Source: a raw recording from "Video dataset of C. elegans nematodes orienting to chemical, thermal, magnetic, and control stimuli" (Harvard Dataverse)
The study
The authors film groups of wild-type C. elegans in chemical, thermal or magnetic conditions and matching controls, to compare how the animals move. This is one recording of many, not chosen for what it shows.

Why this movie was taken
It is experiment 7 of the sham-current control for the magnetic assays. Coils carry the current used for a 0.65 gauss field, but antiparallel, so there is no net coil field, only any heat or electrical disturbance. Nominally 20-30 day-1 adult N2 worms are placed in a droplet at the centre of a 10 cm agar square; they can crawl away only once it is absorbed, at an unrecorded time. Single greyscale view, no fluorescent marker; worms are small bright curves that merge when clumped and may leave or re-enter the view. About the central 36 mm is seen, roughly 56 µm/pixel (inferred). 360 frames, 5 s apart, about 30 min (inferred; no timestamps); undulations are not resolved. Background subtraction dims static features and worms that stay put, and leaves dark halos around clumps. Fixed marks are of unknown meaning. Assays were randomly rotated.

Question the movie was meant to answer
How do the worms move and spread over time under sham coil current, and is any direction favoured?

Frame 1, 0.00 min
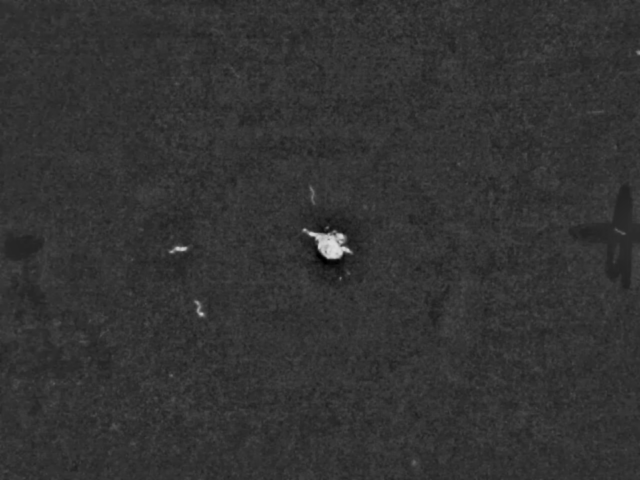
Each worm here is a day-1 adult *C. elegans* hermaphrodite about 1 mm long. It crawls on its side because motor neurons alternately contract its dorsal and ventral body-wall muscles, while a thin water film presses it to the agar so that the bends give thrust. In other work, worms taken off food first search locally, with frequent reversals and sharp turns, then make longer runs. Sensory neurons bias those turns: AFD, for example, detects temperature and has been proposed, though this is disputed, to detect magnetic fields. With antiparallel current there is no net coil field to follow, so the test is whether the group spreads without a common heading, or whether coil heat or electrical disturbance biases it.

Most of the group is still together at the release site, in a bright mass about 2 mm across where individuals cannot be counted. Residual liquid probably holds them by surface tension, although whether the droplet has been absorbed is unclear. Slender projections look like bodies reaching outward, perhaps starting to leave. Three worms are already free, one about 3 mm away and two roughly 8–9 mm away on one side. Their sinuous postures fit crawling, so release probably began before filming, but three animals and a single frame cannot establish a preferred direction.

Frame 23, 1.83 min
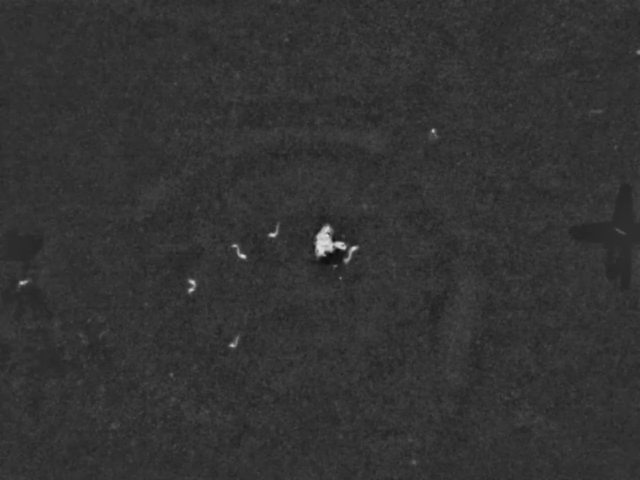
Worms are leaving the group one at a time, which fits the film of liquid at the release site loosening its grip as it soaks in or dries. About five more have separated, the latest still beside the mass, which has shrunk and changed shape as the bodies within it moved.

The free worms behave differently. The one that started about 3 mm out ran nearly 10 mm in 55 s, roughly 0.18 mm/s, doubled back slightly, and was last seen near the edge of view before probably leaving. One newly freed worm makes a steady run the opposite way from most others. Several others hardly gain distance, and one is tightly curled at about 0.9 min, as in an omega turn. Such mixed running and turning suits local search after food removal, when command interneurons switch worms between forward and backward movement.

Five of the six clearly separated worms are on one side, but two began there, so a shared heading is unproven.

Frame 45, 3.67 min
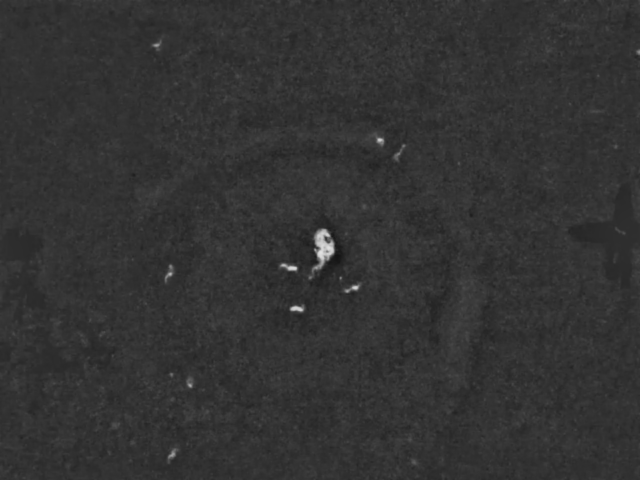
The group keeps breaking up, but leaving it isn't one-way. At about 2.2 min one of the worms nearest the mass appears to head back towards it, and by 2.75 min the worms beside it are no longer separate, having probably rejoined it. Tight local search or residual liquid could cause this; N2 worms are usually weak aggregators. Release then picks up: bodies project in several directions, a worm breaks away at about 3.3 min, and by 3.67 min three are free close to the mass, which now shows gaps between bodies.

The worm on the steady outward run turns back after 2.4 min, so that run was not a held heading. Another curls tightly at 2.4 min, probably in an omega turn, while one lingers in a small area. Two worms meet far from the mass around 3.3 min and then separate.

About nine worms are free, spread more widely than before though still weighted to the earlier side. Some re-enter the view, so counts of visible worms cannot establish a bias.

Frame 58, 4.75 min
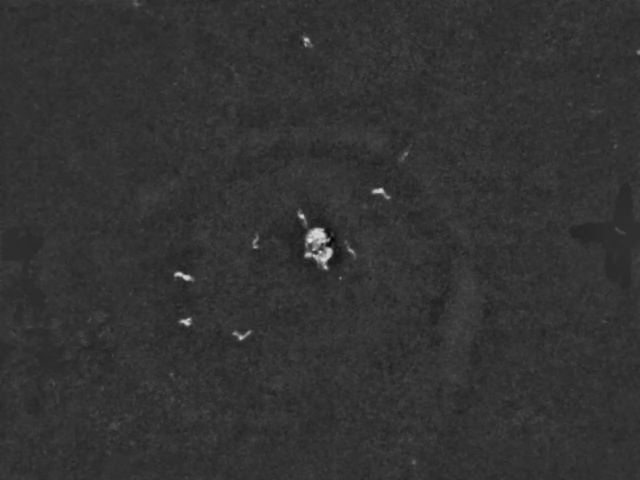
The release site is trading worms with the agar around it rather than emptying steadily. Two of the worms just outside the mass head back around 4.0 min and probably rejoin it. By 4.17 min, about five bodies fan out from that same side, yet most have drawn in again by 4.42 min. Residual liquid could be pulling them back, or they may be reversing; whole-body images every few seconds cannot separate the two. One worm reaching out of the opposite flank does get away, covering about 2 mm in 10 s, and another is now partly or just clear.

Free worms still mix runs with local search. One far from the mass turns outward after 4.17 min and holds its course at roughly 0.15 mm/s, whereas two on the earlier favoured side gain little ground, one curling tightly at 4.42 min.

About eight or nine worms are free, now arranged on several sides of the mass. The early one-sidedness has weakened, which fits chance in who left first better than a shared heading, though numbers remain small.

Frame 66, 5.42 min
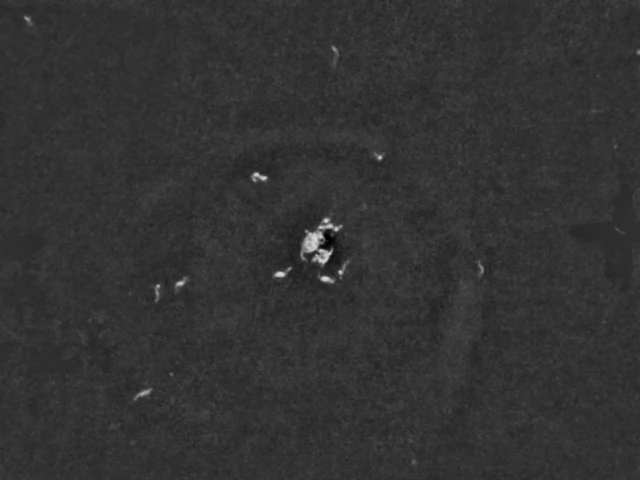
Release from the droplet site is ahead of return over these 40 s. One neighbour goes back into the mass by 4.83 min, but another is free by 5.00 min and a third by 5.42 min. The mass has opened into two lobes with bodies fanning from one end, so the worms' hold on each other or in residual liquid is probably weakening. Both newly freed worms stay beside it.

Among free worms, two on the early favoured side show a turn leading into a run. One curls at about 4.83 min, then travels nearly 5 mm; the other curls at 5.08 min, then covers about 4 mm in 20 s on a different heading. These are probably omega turns, in which a deep ventral bend reorients the worm. A third curls at 5.08 min but gains little ground.

Other runs go opposite ways: one worm covers about 7 mm, then stalls, while another enters at the edge, travels similarly far and turns. With about eleven free on several sides, no shared heading has emerged.

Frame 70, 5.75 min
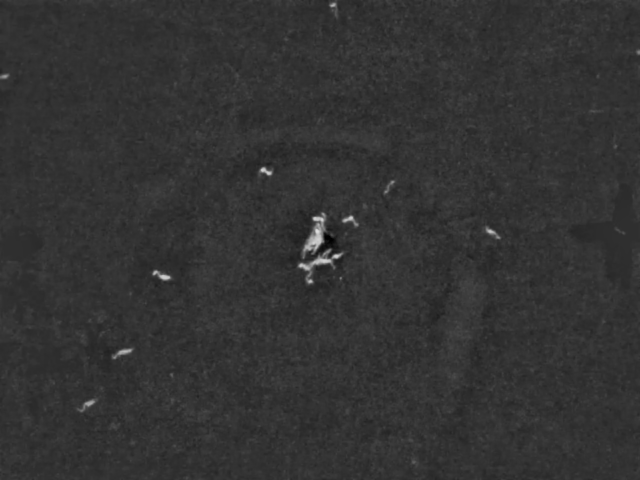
Return now outweighs release, so the advantage gained by 5.42 min was short-lived. The neighbour off one flank heads straight back and reaches the mass by about 5.58 min. The other two are no longer separate by the end and have probably rejoined, although crossing bodies make identities uncertain. One worm gets away from the opposite end, clear by 5.67 min. The group draws out into a tapering bundle and a row of touching bodies, so it is loosening internally even as worms come back. Tight local search, contact or leftover liquid could each cause this.

Farther out, one worm shuttles about 1 mm and returns to its starting point, as a reversal would produce. Another curls at 5.58 min, probably in an omega turn, and gains little ground. A third stays compact, then straightens and heads inward. Two others run outward on the early favoured side at roughly 0.16–0.2 mm/s, while one heads for a different edge. About nine are free, with no common heading.

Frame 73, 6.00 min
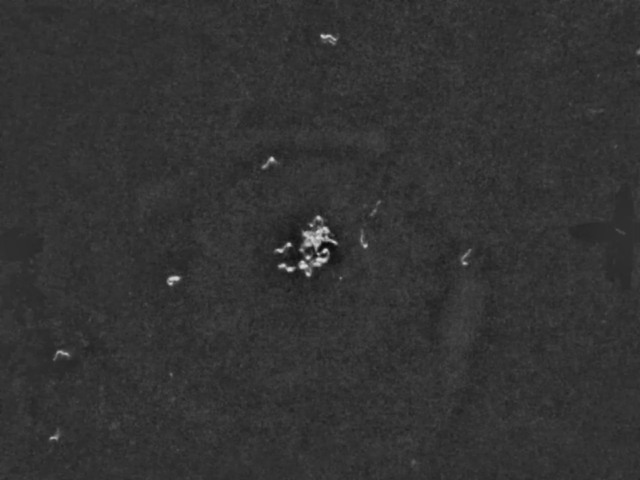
Release picks up again, and the two newest worms come out on the same flank. They extend from the mass from 5.83 min, and by 6.00 min one is clearly free and the other is just clear or barely touching. Worms fanning out earlier mostly drew back, so these may not stay out. Inside the group, the bundle and row have broken into separately visible, deeply curved bodies with gaps between them. Each worm can now bend with less constraint, probably because the residual liquid and body contact holding them have weakened.

Farther out, two worms keep running outward on the early favoured side, at about 0.23 and 0.17 mm/s. Others turn instead: one on the opposite side doubles back and comes about 2 mm inward, while two more fold or curl at 5.92–6.00 min with little gain, probably reorienting. Another comes inward from a different edge. About ten are free, and these opposing courses give no shared heading.

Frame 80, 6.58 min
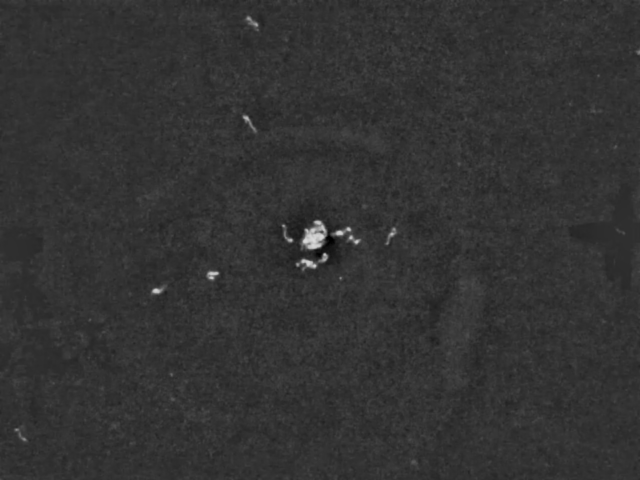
The release group splits instead of simply loosening. The loose, curved bodies seen at 6.00 min draw back into a compact core by 6.42 min, while a few worms stay together as a separate small cluster beside it. The earlier opening was therefore reversible, which weakens steady drying as the whole explanation. Contact between bodies or a shared liquid film could hold each cluster.

The two flank worms part: one rejoins the group by 6.08 min, while the other gets away, gaining about 4 mm before its advance stops near 6.5 min. Another worm reaches out of the core at 6.50 min and is clear by 6.58 min. On the opposite side, the two neighbours come back close to the core; crossings there hide which worms leave or rejoin.

Farther out, one worm runs inward about 4 mm, then slows and changes course, while another runs 4–5 mm across the field. One of the outward runners disappears at the edge after 6.17 min, probably leaving view; the other pauses, then resumes. These courses still differ, giving no shared heading.

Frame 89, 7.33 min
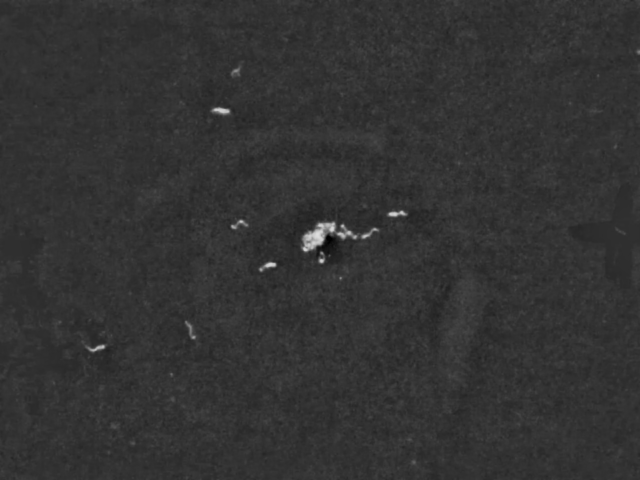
The small cluster beside the core comes apart within about 10 s, so whatever held it, shared liquid or contact, was weak. One worm is clear by 6.75 min but then gains little ground. What stays is apparently a single looped worm, curled from about 6.67 to 7.33 min. That far outlasts a typical omega turn, so it may be coiling repeatedly or held in a bent posture by residual liquid. Another worm comes off the core's own flank near 7.0 min and crosses beside the loop to the opposite side. The core stays packed but lengthens, with bodies trailing from one end, and one worm from that end is clear and heading out by 7.25 min.

Free worms turn often. One beside the core runs out about 2–3 mm, arcs round and doubles back. Another curls at 7.00 and 7.17 min, probably in omega turns, each followed by a new heading, while a third shuttles within about 1.5 mm. Only one holds a long outward course, at roughly 0.1 mm/s. Another disappears at the edge after 6.9 min, and one heads inward from 7.0 min. No shared heading emerges.

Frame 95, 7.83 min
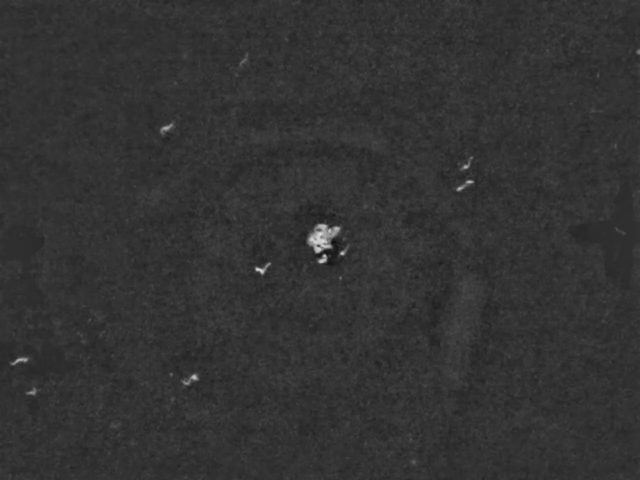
The release group pulls back together while still losing a worm from its trailing end. One body there leaves just after 7.33 min and runs about 6 mm at roughly 0.2 mm/s behind another already outbound. They close up around 7.58 min and end side by side. Trail or contact cues could matter, but leaving from one flank might by itself give similar courses.

Most other trailing bodies draw in, and a neighbour on the opposite side crawls straight back, touching the core by about 7.67 min. One worm remains just outside. The looped worm stays beside the core, strongly bent, making a single omega turn still less likely.

Farther out, one worm runs outward, curls around 7.58–7.67 min, then leaves on a new heading, fitting an omega turn. Another doubles back after nearing a neighbour; contact could have triggered a reversal, but isn't clear. Two others continue outward at about 0.11 and 0.15 mm/s, while a worm enters at the edge and stalls. About nine are free, without a common heading.

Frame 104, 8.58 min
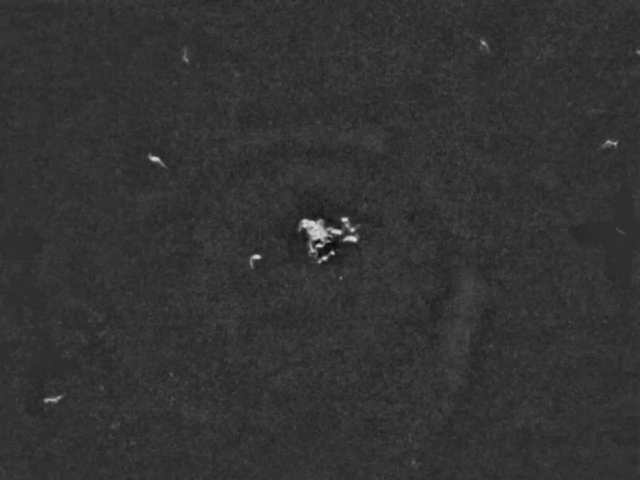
The release group opens, partly closes and opens again, again unlike a steady loosening. Bodies fan from one flank by 8.17 min, draw closer by 8.33–8.50 min, then spread again by 8.58 min, with at least two apparently clear but still beside the core. No worm gets far away. The looped body gives way to a longer, sinuous one after 8.17 min; if it is the same worm, it has uncurled and was not permanently stuck.

The two outbound worms that ended side by side now part almost at right angles, at roughly 0.15 and 0.19 mm/s, so any trail or contact cue did not keep them together. On the opposite side, one runs about 8 mm and then backs up slightly, while two others disappear at the edge after 8.17 min, probably leaving view. The worm near the core stays hooked with little net movement, and two farther out turn or shuttle, fitting local search. Opposing runs still give no shared heading.

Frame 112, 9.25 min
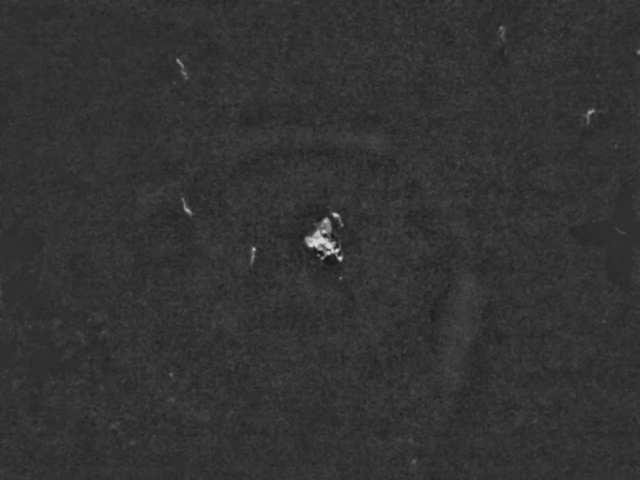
Three separated worms turn at nearly the same time, and all three then head back inward. Two on the earlier favoured side fold into compact shapes at 8.83–8.92 min, as in omega turns. One of these reverses its outward course and runs inward at about 0.12 mm/s. The third curves round near another edge, then stalls. Vibration sensed by touch neurons could synchronise turns, but frequent local-search turns coincide by chance too, and the worm near the core merely straightens, with little net movement.

Elsewhere, the worm that backed up earlier goes inward briefly, then moves out at roughly 0.2 mm/s and probably leaves view by 9.17 min. Another is lost at the opposite edge, where one enters within about 15 s, perhaps the same animal, and runs inward at about 0.19 mm/s.

The fanned bodies draw into the core by 8.83 min. A body beside another flank separates, touches and nearly clears it again, so no lasting release is evident. Inward courses from different sides oppose a common heading.

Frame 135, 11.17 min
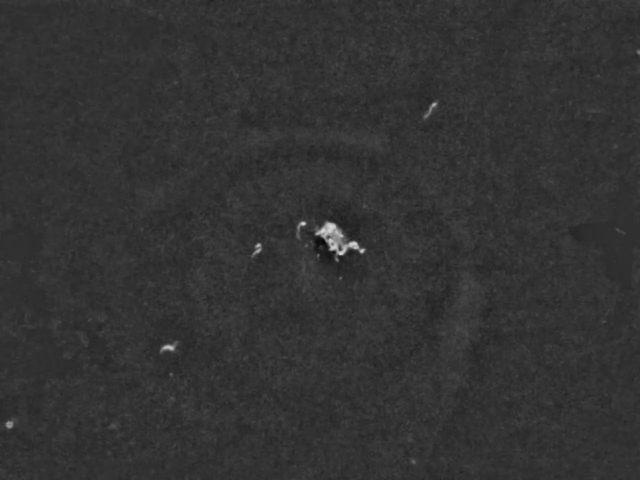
The release group first packs tight, then frees another worm. Bodies draw in from 9.58 to 9.92 min and begin projecting by 10.17 min. By 10.50 min, two worms are clear on one side and another on the opposite flank. That last worm probably accounts for a run of about 7.5 mm at 0.17–0.21 mm/s over the next 40 s. The other two stay local, with only one clear by 11.17 min, so the other has probably rejoined. Residual liquid or local search still fits this exchange.

The worm near the core holds the same bent posture from 9.92 to 11.17 min. Undulation should change its shape, so it has probably paused; it shifted before 9.58 min, so it is alive.

Farther out, one worm enters at an edge, turns, runs back out and coils tightly. Another reverses an inward course, then curves away. Three outward-moving worms disappear from view near two different edges by 10.50 min, so fewer free worms now means dispersal. No shared heading emerges.

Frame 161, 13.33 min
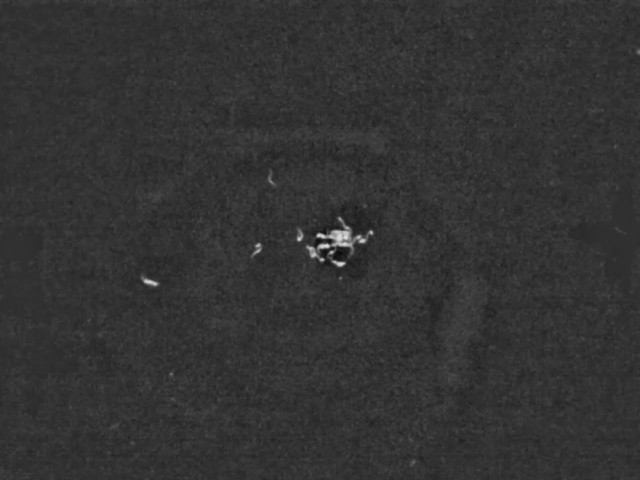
The release group alternates between packing and opening, and near the end it frees one worm that keeps going. Bodies project at 11.92 min, pull together by 12.25 min, then spread by 13.33 min into curved bodies around open gaps. A worm about 2 mm off one flank at 12.25 min is touching again or gone by 12.58 min, and others beside the group appear only briefly. At about 13.08 min, though, one comes off the flank facing the paused worm and is nearly 5 mm out by 13.33 min, at roughly 0.2 mm/s. Weak adhesion by leftover liquid, or tight local search around the site, could still hold back the rest.

Away from it, one worm, if it is the same animal throughout, crawls roughly 16–18 mm but ends only about 4 mm from its start. Repeated reorientation would produce this, and it argues against a held heading. Another leaves outward at about 0.24 mm/s, while a worm at that same edge, perhaps the same one, comes about 5 mm inward by 12.4 min, turns round and is lost at that edge again near 12.9 min.

The paused worm has now kept its posture for over 3 min, suggesting quiescence, sticking or injury rather than a brief stop. With about four clearly free, no shared direction can be inferred.

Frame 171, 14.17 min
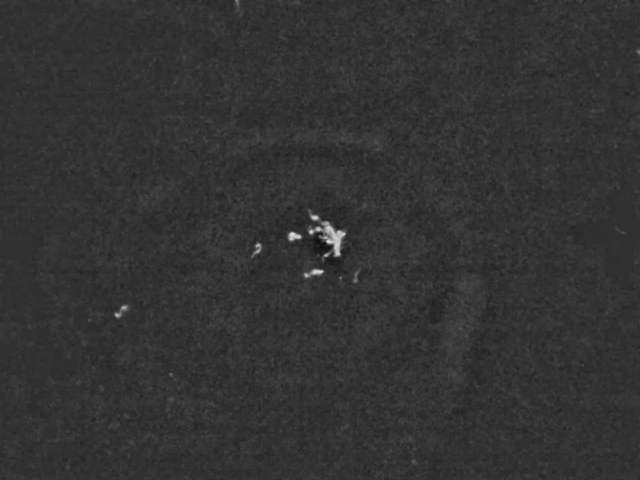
The release group keeps exchanging worms nearby while one clean escape is completed. The worm that left the group near 13.1 min holds a nearly straight outward course, another 10 mm at 0.2 mm/s, and reaches the edge by 14.17 min, probably with forward command interneurons dominating. Its exit shows that no remaining liquid or contact is strong enough to prevent a sustained run.

For the others, local exchange continues. The neighbour beside one flank at 13.33 min has probably rejoined by 13.50 min, and two bodies clear on other flanks by 13.58 min are back in contact by 13.75 min. From 13.92 min bodies separate again, and by 14.17 min three objects sit free within about 3 mm of the core, one so compact that it may be a folded worm or a touching pair. None of these has made a long run, as local search or leftover liquid would explain.

Farther out, another worm runs outward, bends sharply near 13.58 min, heads off at an angle, then doubles back after 13.92 min. One sustained run does not establish a group heading.

The paused worm remains fixed past 4 min, making a brief pause still less likely.

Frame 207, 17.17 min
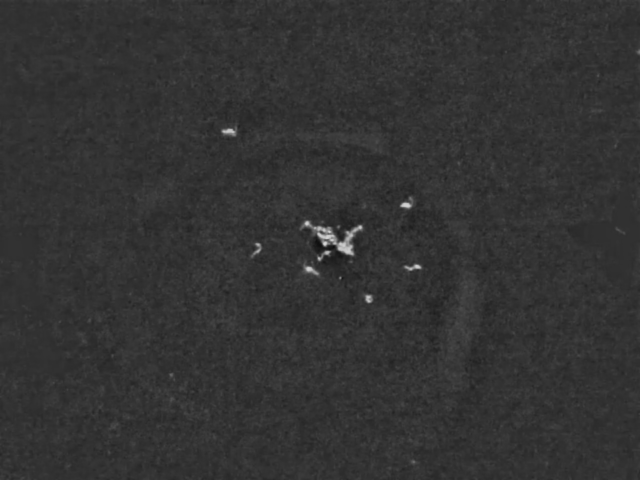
Release finally outpaces return. Until about 16.5 min the group keeps trading worms: the three objects around it at 14.17 min mostly close up by 14.67 min, and single worms then appear beside different flanks without establishing lasting escapes. Worms then leave its far side, away from the paused worm, one after another: the first is clear by 16.58 min, a second by 16.83 min and a third by about 17.1 min. By 17.17 min these three are about 4–5 mm out, and a fourth sits just off the core. They come off neighbouring flanks, so a shared exit could explain their clustering without a shared heading. The bodies left behind show gaps, consistent with weaker contact or liquid film.

The distant worm, if the same throughout, runs about 5 mm, stalls, runs inward another 5 mm, then curves slowly, still mixing runs and turns. The paused worm has not travelled for over 7 min, but it is not rigid: from about 14.9 min its folded end slowly opens. It is therefore neither stuck along its whole length nor simply frozen, and slow relaxation of body-wall muscle, or weak movement of one end, fits better.

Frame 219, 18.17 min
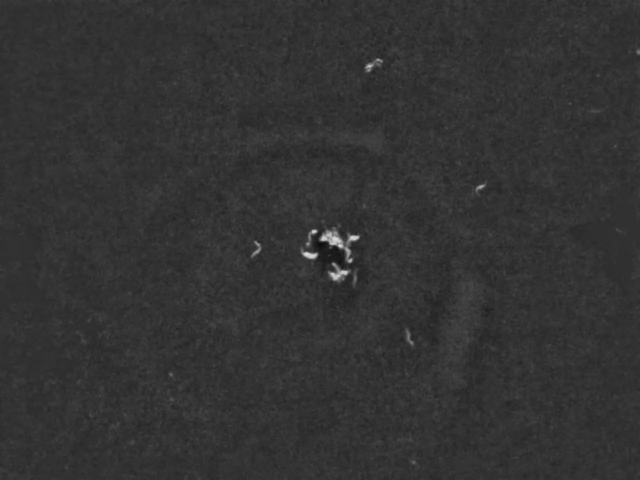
Release and return run side by side again, so the advantage I gave release at 17.17 min was short-lived. Two of the three worms then clear have turned inward by 17.34 min and probably rejoin. The third runs outward at roughly 0.13 mm/s, folds up at 17.84 min, probably in an omega turn, and ends heading partly back.

Two other worms leave from different flanks after about 17.5 min and keep going, at roughly 0.2 and 0.17 mm/s, which fits sustained forward runs. Another goes out about 2 mm, folds, and comes back beside the group. The distant worm turns outward and is lost at the edge after 17.84 min.

Those left behind have opened into an arc around an empty centre, its darkness being the subtraction halo, not proof of liquid. Weaker contact, or a liquid rim holding bodies at the margin, could do this. The paused worm stays in place past 8 min, while its hooked end keeps opening into a shallow curve. In other work, activating the RIS neuron stops locomotion while muscle tone holds the posture (PMC6736843); whether anything similar acts here cannot be seen. The lasting exits diverge, giving no shared heading.

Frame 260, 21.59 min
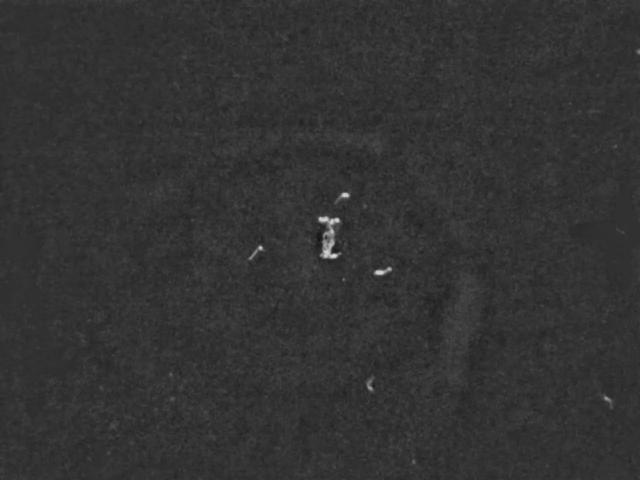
The release group is now draining through sustained runs, although some worms still come back. Two worms leave different flanks near 18.6 min, run about 8 mm at roughly 0.2 mm/s, meet near 19.4 min and part. One leaves from the paused worm's side near 19.9 min and runs outward at about 0.23 mm/s until lost at the edge after 21.17 min, and another leaves a further flank from 21.0 min at about 0.19 mm/s. Against this, of two worms just outside one flank at 18.75 min, one probably rejoins by 19.25 min, while the other passes the group, goes 5–6 mm out on the far side and is back beside it by about 20.4 min. A trailing row extends at 20.42 min and separates by 21.00 min; by 21.59 min a narrow column about 2 mm long remains.

Near 19.84 min one distant worm touches another. They separate: one is lost at the edge, the other crawls about 13 mm inward, ending some 3 mm from the group. Far-out worms therefore still turn right round.

The paused worm straightens between 18.58 and 18.92 min, shifts one end until about 19.2 min, then folds or bends that end tightly and holds it. No neighbour touches it in these frames, so it is alive and moved itself, which favours intermittent quiescence or partial injury over sticking. Exits in several directions give no shared heading.

